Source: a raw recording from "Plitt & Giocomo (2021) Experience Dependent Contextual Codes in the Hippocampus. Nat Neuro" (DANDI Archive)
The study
Head-fixed mice run virtual linear tracks whose appearance blends between two extremes (morph 0 and 1) during two-photon imaging of hippocampal CA1. Groups with different track experience are compared, to ask how prior experience shapes the representation of position and context.

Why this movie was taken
It is one of many sessions, not chosen for its content. Awake male mouse R5 (CaMKII-cre) is in the rare morph group, trained largely on the extremes. Excitatory neurons in the CA1 pyramidal layer express GCaMP6f (AAV1-CAG-FLEX), brighter as calcium rises with firing. Left: fluorescence. Right: same field, rise above each pixel's clip median divided by local noise; fine speckle is noise. Clip 0-44.95 s, 140 frames, about 0.32 s apart; each averages 5 raw frames, with 2x2 binning, rigid alignment and smoothing over neighbouring frames, so fast events are blurred. Scale not recorded. Laps: 39 (morph 0) 2.8-20.4 s; 40 (morph 0) 24.8-38.8 s; 41 (morph 1) from 44.2 s. Rewards: 9.7 s (315 cm), 32.2 s (285 cm). Licking: 9.6-11.3, 19.7-19.9, 32.1-33.8 s. Slowest running (5-6 cm/s) about 10-16 s.

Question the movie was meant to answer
Which cells in the field are active, and when, relative to track position, running, reward and the intervals between laps?

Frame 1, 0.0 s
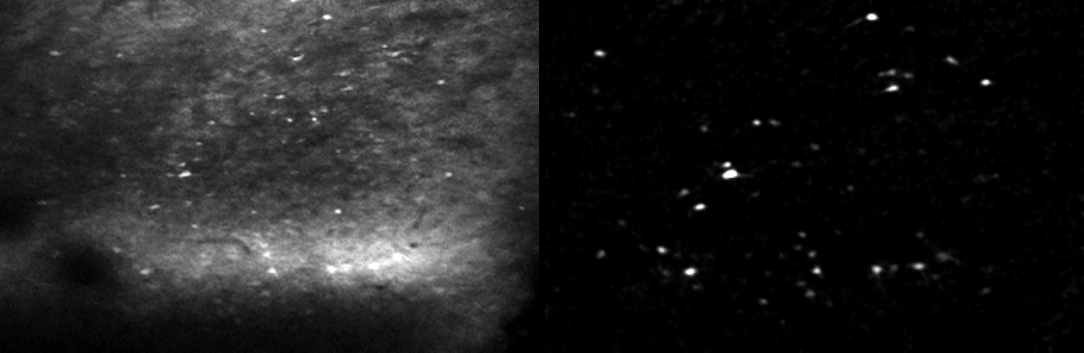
The field is the pyramidal layer of dorsal CA1, where GCaMP6f in excitatory neurons turns spike-driven calcium entry into fluorescence. In other recordings, many CA1 pyramidal cells are place cells. Each fires over a limited stretch of track, driven by CA3 and entorhinal input and held sparse by local inhibition, and different contexts can recruit different sets. Here the mouse will run two morph 0 laps and then begin morph 1, so we can ask which cells repeat at the same place, which follow reward or running, and which fire between laps.

At this moment the mouse is between laps, 2.8 s before lap 39, yet CA1 is not silent. Roughly a dozen scattered somata stand well above their own medians, strongest in a cell near the middle of the field with a smaller active neighbour just beside it. A faint process beside the large cell suggests calcium is raised in a proximal dendrite too. Most of the field stays near baseline, as sparse coding predicts. Some steadily bright cells show no rise, so raw brightness probably reflects expression or resting calcium. These cells could be carrying over activity from the previous lap's end, given GCaMP6f's slow decay, or firing in the interval itself; one frame cannot separate these.

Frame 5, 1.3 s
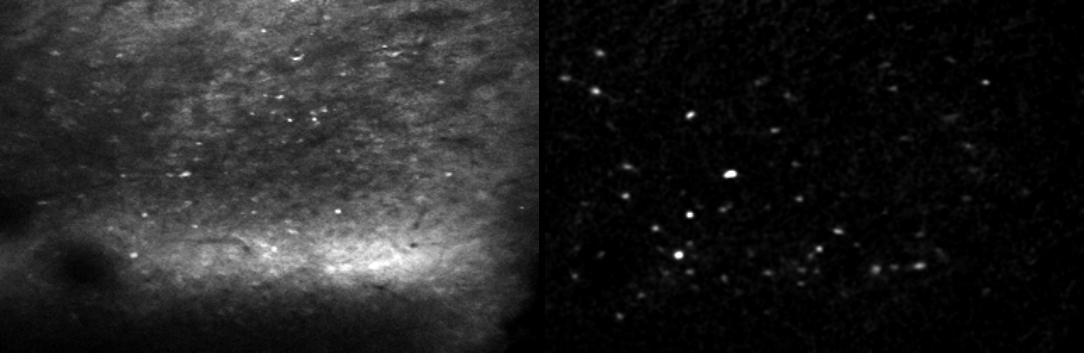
CA1 hands activity from one small set of cells to another while the mouse is still between laps, so the earlier either/or has a mixed answer. Most cells active at the start fade within about a second, including the middle cell's small neighbour and several cells across the field. That pace fits GCaMP6f decay after firing has slowed or stopped, so their calcium may be left over from the previous lap's end or from earlier in the interval.

Meanwhile, two initially quiet somata, one on the edge of the brighter band and one nearer the middle cell, emerge by 0.6 s and are strong by 1.0 s, while a third builds through 1.3 s. These fresh rises show firing within the interval. Their slight stagger argues against one synchronous burst, though smoothing limits that reading. The middle cell stays high as its dendritic signal fades, probably through continued firing or slow clearance of a large calcium load. Whether running or time in the interval drives the newcomers is unclear; the next interval can test it.

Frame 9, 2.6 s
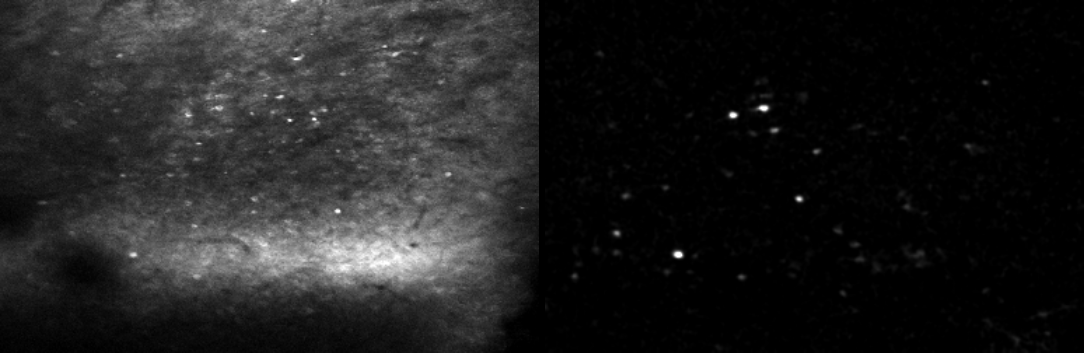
CA1 keeps passing activity along to new cells as the start of lap 39 (2.8 s) approaches, so the interval looks like a staggered relay rather than one shared burst. The middle cell fades steadily to almost nothing by 2.6 s. Having stayed high until 1.3 s, it probably stopped firing around then and is now clearing calcium. The newcomer near it has already decayed by 1.9 s, suggesting a brief burst. The cell on the edge of the brighter band stays strong throughout, outlasting these decays, so it is probably still firing.

Two more somata rise from 1.3 s and are strong by 1.9 s, one with a faint signal along a neighbouring process. A further close pair is weak at 2.3 s and strong at 2.6 s. That pair may be tied to arrival at the track start, especially as temporal smoothing can shift onsets slightly early, or simply be next in the interval. Lap 40's start can test this.

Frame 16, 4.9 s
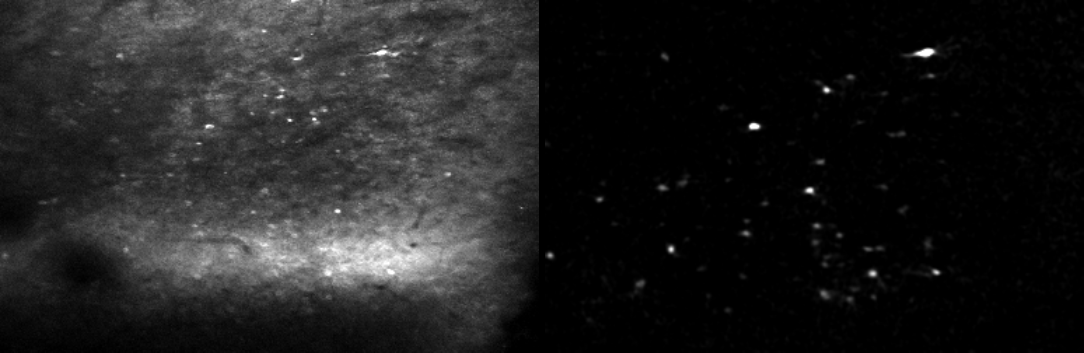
CA1 carries its relay across the start of lap 39 (2.8 s) without a visible break, and different cells take over as the mouse enters the track. The cell on the edge of the brighter band has fallen to about a third of its peak by 3.2 s and is near baseline by 3.9 s, so its firing probably ended around the lap start. The close pair stays strong through 3.2 s and fades by 3.9 s, which fits firing around the track start. Three other somata, well separated, are strong at 3.2 s and fade at different rates.

By 3.9 s a large cell and an elongated neighbour are active. The neighbour declines by 4.5 s, but the large cell intensifies and stays high to 4.9 s, with calcium also raised in processes on both sides. It probably fires a sustained burst whose spikes invade its dendrites; a dendritic plateau is possible but unresolved here. Another soma is strong by 4.5 s, and two more by 4.9 s. This order resembles successive place fields, but time or running could produce it too; lap 40 can test that.

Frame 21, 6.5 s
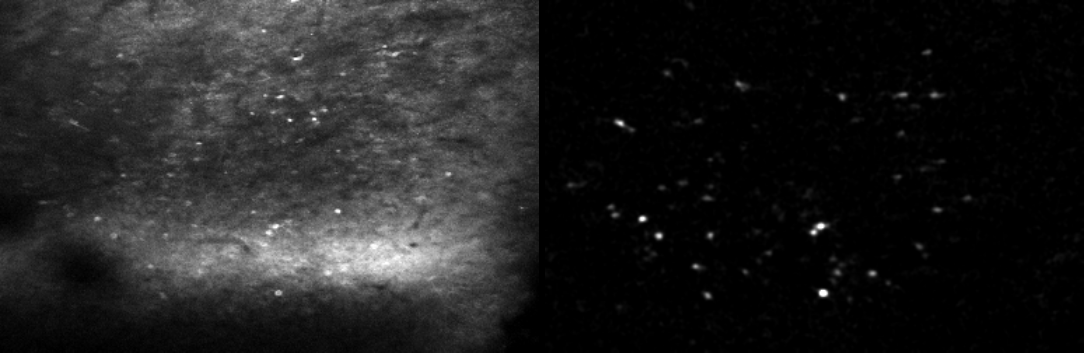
CA1 continues its relay 2 to 4 s into lap 39, with several overlapping cells replaced by others, well before reward or licking. The large cell's processes fade first, by 5.5 s, while its soma stays strong until 5.8 s and is nearly gone by 6.5 s. This suggests its burst ended around 5.2 s. Thin dendrites usually clear calcium faster than somata, though their weaker signal would also drop out of sight sooner.

Two neighbouring somata rise from 5.2 s, peak at 5.5-5.8 s and fade by 6.5 s, like brief bursts. A cell beyond the brighter band instead stays high from 5.2 to 6.5 s, probably with repeated firing. An adjacent pair emerges by 5.8 s and strengthens, two more somata are strong by 6.1 s, and an elongated cell appears at 6.5 s. Cells active together lie far apart, and neighbours often differ, consistent with CA1's known lack of an orderly anatomical map of place. Position remains the likely driver, but elapsed time or running is not excluded.

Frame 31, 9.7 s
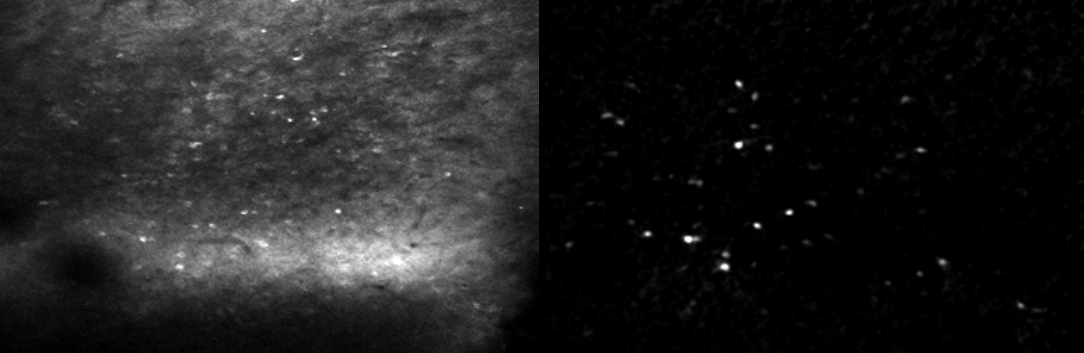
CA1 keeps its relay going along lap 39, then recruits a largely new set of cells as reward arrives at 315 cm. The adjacent pair fades by 7.1 s, and the cell beyond the brighter band, which peaked at 6.5 s, is weak by 8.1 s. The elongated cell peaks near 7.1 s and declines slowly through 9.7 s. Another soma stays raised from 6.8 to 9.7 s, with a peak near 7.8 s and a plateau after it, so it probably fires repeatedly; its close neighbour is active only around 7.4-8.4 s. Two somata strong at 9.1 s, one above the other, have nearly faded by 9.7 s.

Between 9.1 and 9.7 s, at least six separate somata become strong, one with a faint process. This coincides with the first licks (9.6 s) and reward, but smoothing blurs which came first, so approach, licking, reward or place could drive them. Lap 40's reward, 30 cm earlier, may help separate these. The changeover happens before the slowest running.

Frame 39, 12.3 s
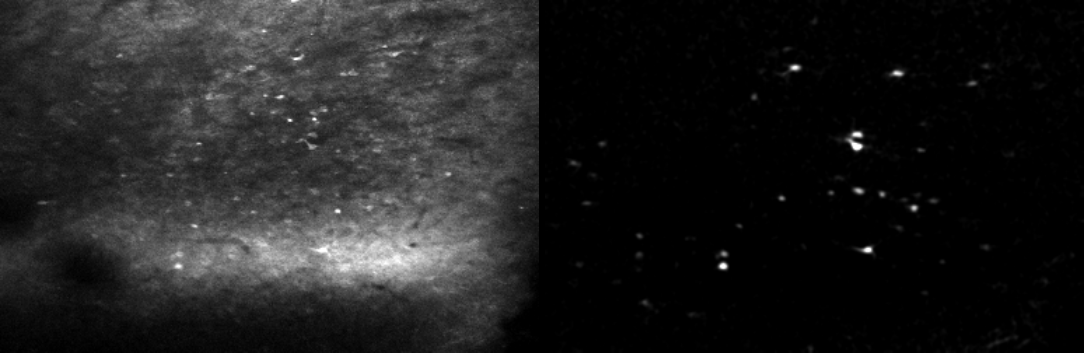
CA1 falls nearly quiet as the mouse licks, then recruits a mostly new set of cells once licking ends. The reward-time somata fade together from 10.0 to 10.7 s, and by 11.0-11.3 s only about one cell is strong. Steadily bright cells stay in view, so loss of focus is an unlikely cause. The reward group was probably a brief burst, not sustained by licking. Slowing could have weakened place-cell drive, but it cannot be the whole cause: about ten cells are strong again by 12.0 s, while the mouse is still moving at only 5-6 cm/s.

That dispersed group includes a row of somata and two touching bodies with a process, which intensify by 12.3 s; they may be two cells or parts of one. Two more somata and a band cell with a process become strong at 12.3 s. The mouse has advanced less than 10 cm since 10 s, so position changes too little to explain such a turnover easily. The stagger favours a renewed relay, though a sharp-wave-ripple-related burst cannot be excluded. A close pair in the band, active at reward, rises again, so it is not tied to reward alone.

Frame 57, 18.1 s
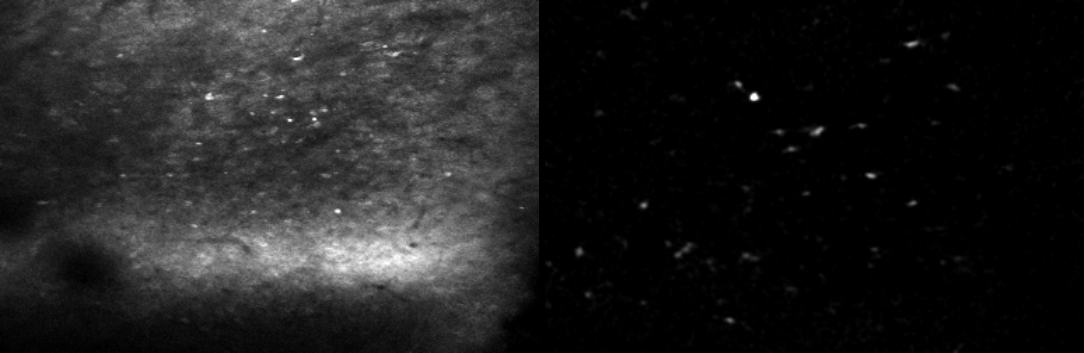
CA1 stays well populated through the first half of the slowest running, thins briefly, then re-engages many of the same cells together near 16 s. Ten to fourteen cells are strong from 12.3 to 14.2 s, as many as in fast running, so slow movement alone does not silence the relay; only about four remain at 14.9 s. The touching bodies are most likely two cells, since the upper fades by 13.3 s while the lower stays strong. A soma toward the middle, strong from 13.3 s, holds to about 15.8 s, and two band cells also persist, as if firing repeatedly.

By 16.2 s about sixteen scattered somata are active. Most of them, including the lower touching cell and an upper-field cell that had gone dark, were already active at 12.0-14.3 s. The mouse moved only from about 322 to 345 cm in that time and barely at all from 14 to 16 s, so cells may fire again because it lingers in their fields. Sharp-wave-ripple reactivation during the near-stop, or a drive as running resumes, is also possible. Nearly all are faint by 17.1 s, implying a brief event. By 18.1 s mostly different cells appear, led by one strong soma, consistent with the relay resuming as the mouse speeds up.

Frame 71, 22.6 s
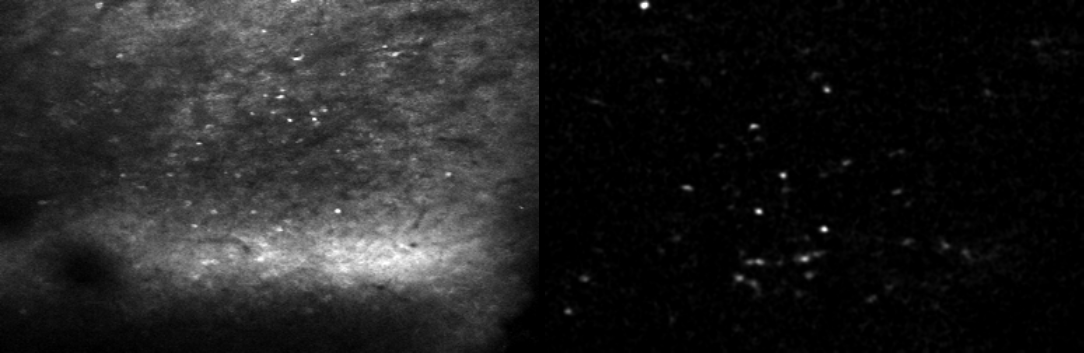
CA1 moves through several sets of cells as lap 39 ends, then assembles a new group in the interval. The strong soma of 18.1 s is nearly gone by 18.8 s, when another peaks; both are at baseline by 19.7 s, so each probably fired a short burst. The scattered somata seen at 19.7 s coincide with the brief licks, but also with the track's end, and most have faded by 20.4 s.

A cell at the field's upper edge behaves differently. It is strong at 19.7 s, with calcium raised in an adjacent process, and still high at 22.6 s, so it probably fires repeatedly across the lap boundary. Another soma stays strong from 20.4 to 22.0 s; it had also fired at 4.9-5.5 s, early in lap 39, so interval activity can reuse a cell active on the track. Two band cells peak near 21.0 s and fade.

After a sparse 22.0 s, several somata and a row in the band appear together at 22.6 s. The mouse is running fast here (mean 53 cm/s from 22 to 24 s), so a shared drive is likelier than a sharp-wave ripple, which in other work belongs to sleep and awake immobility (PMC3704589). The first interval's sustained band-edge cell is silent, so this interval does not simply repeat it.

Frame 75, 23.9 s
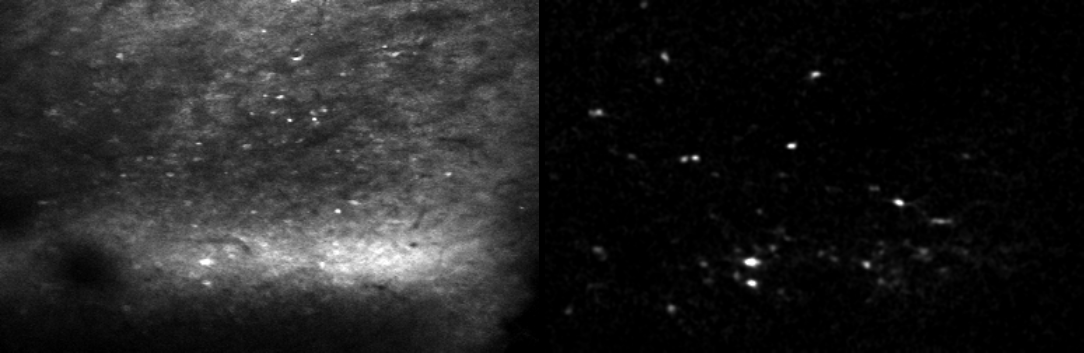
CA1 lets the group that appeared together at 22.6 s fall silent together, then builds a new set one after another before lap 40 (24.8 s). The group's somata and the band row hold through 23.0 s and are faint or gone by 23.6-23.9 s. This shared rise and fall suggests a common drive; with the mouse running at about 53 cm/s, a ripple-related burst is unlikely. The upper-edge cell also fades after 22.6 s, so its long firing across the lap boundary has ended.

The replacements are staggered. A mid-field soma is weak at 23.0 s and strong from 23.3 s; one of two neighbouring somata leads its partner; and two close band cells become strong by 23.6 s. Another soma flares by 23.9 s with calcium in a thin process, probably a dendrite invaded by spikes. This looks more like the relay than a single burst. The band cells precede the lap start by over a second and are not the pair active at lap 39's start, which lay in the upper field.

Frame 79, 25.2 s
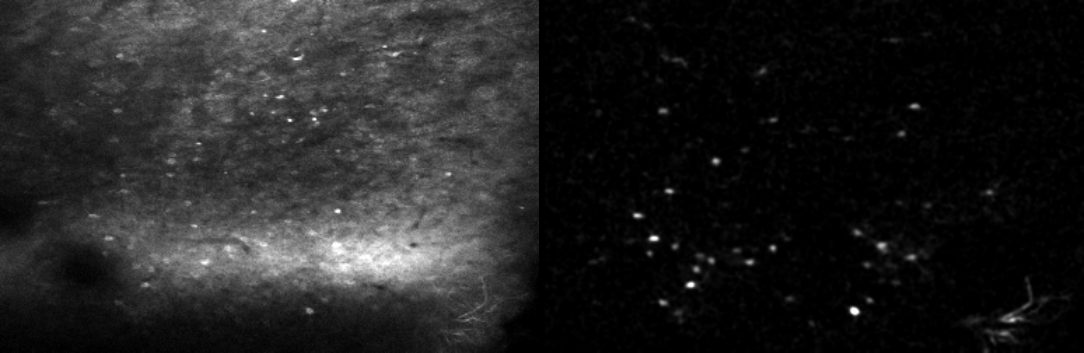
CA1 hands off to a new set of cells as lap 40 begins (24.8 s), and a whole dendritic arbor fills with calcium beside the band's far end. The interval cells leave first: the mid-field soma and the neighbouring pair fade by 24.6 s, and the cell with the thin process by 24.9 s. The two band cells decay unequally, the smaller gone by 24.9 s and the larger still weakly raised at 25.2 s. The pair active across lap 39's start stays silent.

A nearby band cell peaks at 24.6-24.9 s, bridging the boundary. A soma below the band is clear by 24.9 s and strong by 25.2 s. It is one of the three somata strong at 3.2 s, just after lap 39 began, so it has now fired at the start of both morph 0 laps. A loose group toward the band's other end also strengthens by 25.2 s.

The arbor is faint at 24.9 s and bright along several branches by 25.2 s. Such joint rise suggests one neuron's dendrites, its soma probably out of plane, invaded by a spike burst or generating a dendritic plateau. Calcium alone cannot tell which.

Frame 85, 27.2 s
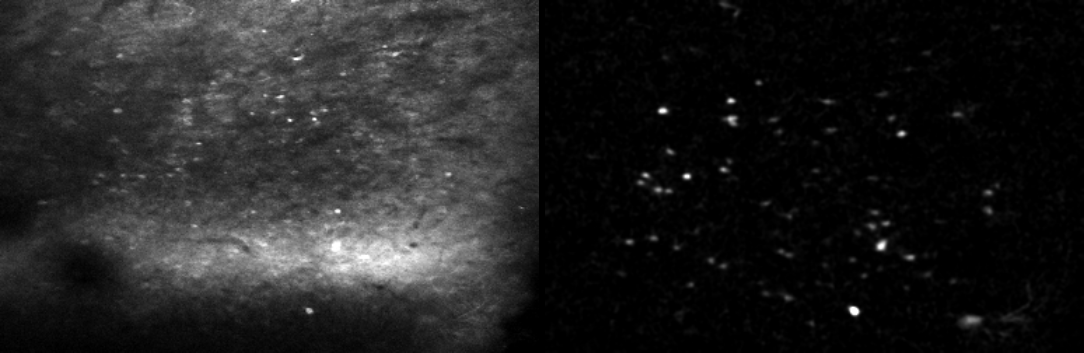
CA1 keeps its relay going 0.4 to 2.4 s into lap 40, with brief bursts layered over a few long-firing cells. Most of the loose track-start group fades from 25.5 to 26.2 s, consistent with firing tied to the start. A soma nearer mid-field peaks at 25.5-25.9 s and is almost gone by 26.5 s, as its immediate neighbour takes over and then weakens by 27.2 s. The soma below the band stays strong throughout, so it probably keeps firing. An upper-field soma, weak and fading at first, becomes strong by 26.8 s, evidence of renewed firing.

The arbor stays bright to about 26.2 s, then its fine branches dim, leaving a diffuse body at their base by 27.2 s. This may be the slightly out-of-focus soma or a thick dendrite, clearing calcium more slowly.

At 27.2 s a tight cluster of somata appears nearly together beside a stronger cell. Shared place drive or a brief population event could explain it.

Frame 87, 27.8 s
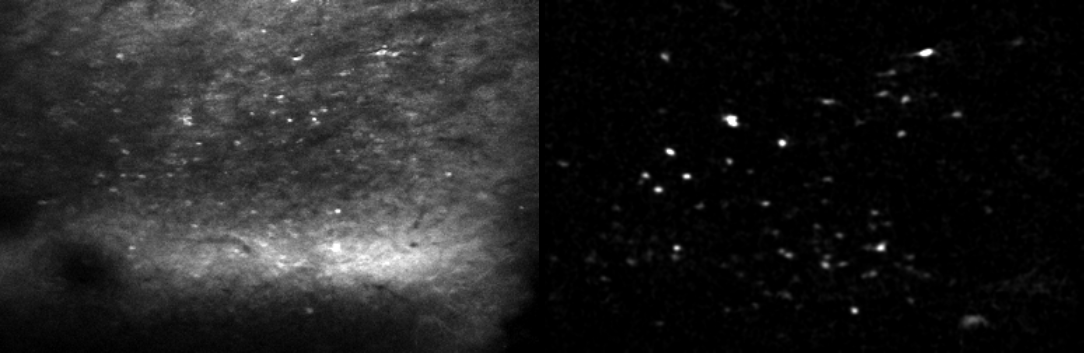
CA1 replaces much of its active set again 2.4 to 3.0 s into lap 40, and brings back the large upper-field cell of lap 39. That cell, elongated with a process, appears at 27.5 s and is strong by 27.8 s. On lap 39 it rose 1.1 s after the start, now 2.7 s after it, but both times the mouse was about 40-60 cm along the track. That fits a place field better than a timer. Lap 39's weaker elongated neighbour and another upper-field cell also return faintly. A mid-field soma and a two-lobed body, possibly two touching cells, are strong by 27.5-27.8 s.

The cluster seen at 27.2 s splits up: one soma strengthens by 27.5 s as its immediate neighbour vanishes, a third nearby cell intensifies, and the stronger companion stays high. These diverging courses weaken the single-burst reading and favour overlapping fields with different onsets and ends.

The soma below the band, high since about 25.2 s, drops sharply by 27.8 s, so its long firing has probably ended. The arbor's fine branches are almost gone, but its base stays raised, consistent with slower calcium clearance in a larger compartment.

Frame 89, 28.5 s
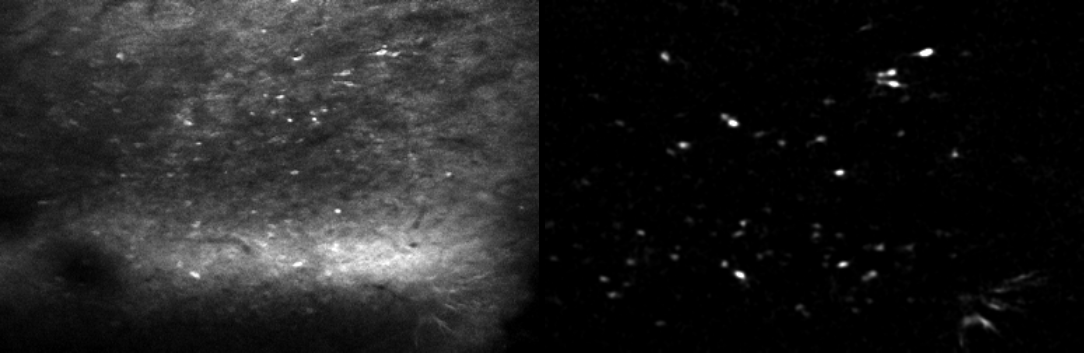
CA1 moves to another set 3.0 to 3.7 s into lap 40, and a second arbor lights up beside the band's far end. Its branches are faint at 28.1 s and clear at 28.5 s, with an arched process brightening below them. They run along different paths from the first arbor's and spread from a different point, so the first arbor has not simply fired again. Most likely a neighbouring neuron is now firing, its dendrites invaded by spikes or generating a plateau.

The cluster's remaining somata, despite their different onsets, dim together by 28.1 s and nearly vanish by 28.5 s, so a shared end to their drive is possible. Another soma then emerges right beside them. The mid-field soma is weak by 28.5 s, a brief burst, while the large upper-field cell stays strong at about 100 cm, as it was near there on lap 39. The two-lobed body is most likely two cells, since one lobe fades faster than the other.

Two adjacent upper-field cells with processes rise in turn, and a central soma and two band cells also strengthen, consistent with the relay continuing.

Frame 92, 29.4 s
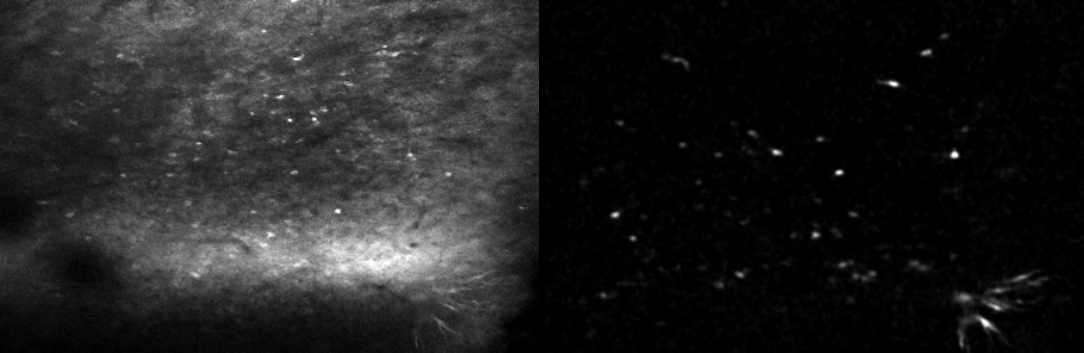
CA1 thins out its active set 3.7 to 4.6 s into lap 40, while the second arbor beside the band gains calcium. Its branches brighten together to a plateau at about 29.1-29.4 s, and a rounded body where they converge keeps rising. The body lies apart from the first arbor's base, which supports a different neuron. A rise lasting about a second probably involves repeated bursts or a prolonged plateau rather than a single brief spike burst.

The soma that emerged beside the old cluster fades by 29.1 s, and the large upper-field cell and the strongest band cell are weak by 29.4 s. The large cell thus falls as the mouse nears 150 cm, close to where it fell on lap 39. Of the two adjacent upper-field cells, one is nearly gone by 29.1 s while its neighbour stays strong with its process, so their drives differ. The central soma peaks around 28.8-29.1 s, then declines.

Replacements are fewer: a soma above the arbor is strong from 28.8 s, and two others become strong at 29.4 s, consistent with staggered fields. In the far upper field, a curved process becomes clearer as the adjacent soma dims; it may be that cell's dendrite or another neuron's.

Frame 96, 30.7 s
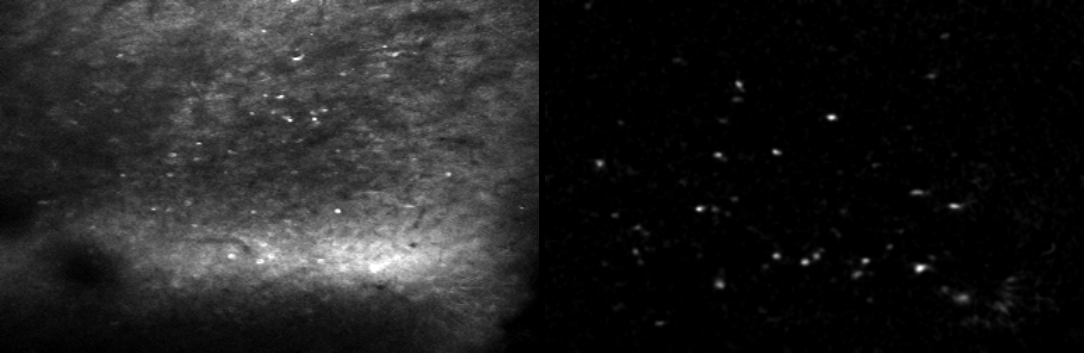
CA1 ends one set of activity 4.6 to 5.9 s into lap 40 and recruits another while reward and licking are still over a second away. The second arbor's event ends: its branches hold to about 29.8 s, dim sharply by 30.1 s and are almost gone by 30.7 s, while the rounded body at their base peaks near 29.8 s and fades more slowly. The first arbor ended in the same order, so two neurons now fit faster calcium clearance in thin dendrites than in a larger compartment. The central soma and the upper-field cell with its process drop by 29.8 s, and the soma above the arbor fades by 30.4 s.

Replacements are staggered. A band cell near the arbor builds from 29.8 s and stays strong, a soma below the band peaks near 30.1 s, and two neighbouring elongated cells rise together by 30.4 s. Several upper-field, mid-field and band somata then strengthen at 30.7 s. One of them, weaker now, was raised from about 175 to 305 cm on lap 39, and the mouse is again in that stretch, near 220 cm. Position or approach to reward could drive this last group, or a brief population event; reward delivery and licking cannot.

